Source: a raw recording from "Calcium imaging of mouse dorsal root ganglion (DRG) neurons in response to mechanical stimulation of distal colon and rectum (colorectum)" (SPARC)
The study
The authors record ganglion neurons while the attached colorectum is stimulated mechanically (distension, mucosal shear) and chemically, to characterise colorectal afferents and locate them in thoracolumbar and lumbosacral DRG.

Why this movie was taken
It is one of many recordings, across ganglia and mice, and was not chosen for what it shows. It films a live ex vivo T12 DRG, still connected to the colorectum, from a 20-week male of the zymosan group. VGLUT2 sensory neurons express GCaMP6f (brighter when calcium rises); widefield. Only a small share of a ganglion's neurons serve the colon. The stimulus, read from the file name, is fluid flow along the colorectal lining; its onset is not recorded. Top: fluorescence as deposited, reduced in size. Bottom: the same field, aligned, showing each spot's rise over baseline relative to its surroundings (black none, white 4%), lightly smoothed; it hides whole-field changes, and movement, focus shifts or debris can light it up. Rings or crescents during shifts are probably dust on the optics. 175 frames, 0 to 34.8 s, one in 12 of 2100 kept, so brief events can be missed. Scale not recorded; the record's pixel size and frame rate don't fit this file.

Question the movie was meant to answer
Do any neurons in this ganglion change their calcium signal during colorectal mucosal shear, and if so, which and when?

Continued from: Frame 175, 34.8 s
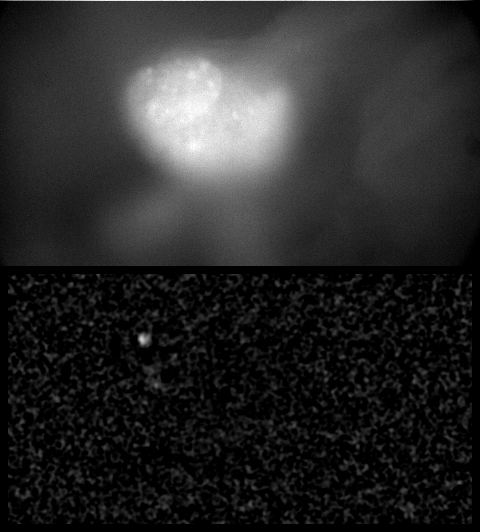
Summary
Spikes from peripheral endings can invade DRG somata, open voltage-gated calcium channels and brighten GCaMP6f; pumps, exchangers and mitochondria then lower calcium. Most resolved neurons stayed quiet, but three in the rounded lobe probably fired.

The first began with raised calcium, cleared it by about 3.5 s, then rose from 5.0 s to a plateau by 6.2-6.6 s, at least 6% brighter against its surroundings. Repeated spiking best fits this. It declined slowly from about 24 s and neared its quiet level only at the end; its loss from the relative-change view at 29 s reflects the display baseline.

The second, near the lobe's outer edge, rose from about 14.3 s, partly cleared by 19.6 s, rose again and stayed high from 22.8 s to the end. The third, a small cell against the first, was active from 0.6 s, fell quiet by 13 s, then fired bursts peaking near 19.6, 22, 24, 25.8 and 33.2 s. A broad glow beside it, from about 18.6 s, may be a fourth, deeper cell.

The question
Partly. Three neurons probably changed their calcium. Movement and focus do not explain them: other somata kept their brightness and sharpness, and the second and third changed while the ganglion lay still.

Flow onset is not recorded, but the ganglion shifts slightly at 5.6-5.8 s and back at 27.4-27.6 s. A deeper shear recording of this ganglion shows a similar shift near 5 s that reverses near 26.5 s, so this pair probably marks the flow. If so, the first neuron's rise lies close to flow onset, though it begins slightly before the visible shift, and its slow decline starts before the end. In a distension recording of the same field the first neuron's site also brightens, late in the record, which supports a colorectal afferent. The second starts about nine seconds in and outlasts the second shift; the third was active beforehand. Shear is therefore a plausible cause for the first, unproven for the others. There is no no-flow control or repeat, and deeper or brief responses could be missed.

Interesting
1. The first and second neurons start about nine seconds apart, and the second outlasts the first. Under flow, this could reflect different thresholds, adaptation or indirect epithelial signalling. The difference is fairly certain, its cause unknown. Repeated timed flow steps, with and without serotonin-receptor block, would test this.

2. The third neuron touches the first but follows its own course, quiet while the first is fully loaded. That argues against scattered light and against tight coupling between them. Coupling through glial gap junctions increases in DRG of mice with colonic inflammation (PMC4602093); confocal imaging with gap-junction block could test for it.

3. The first neuron's late fall, over more than ten seconds, is much slower than its clearance of the smaller load at the start, about three seconds. Waning firing would explain this better than clearance alone, with moderate confidence. Simultaneous spike recording, or silencing the nerve to reveal the true resting level, would test it.

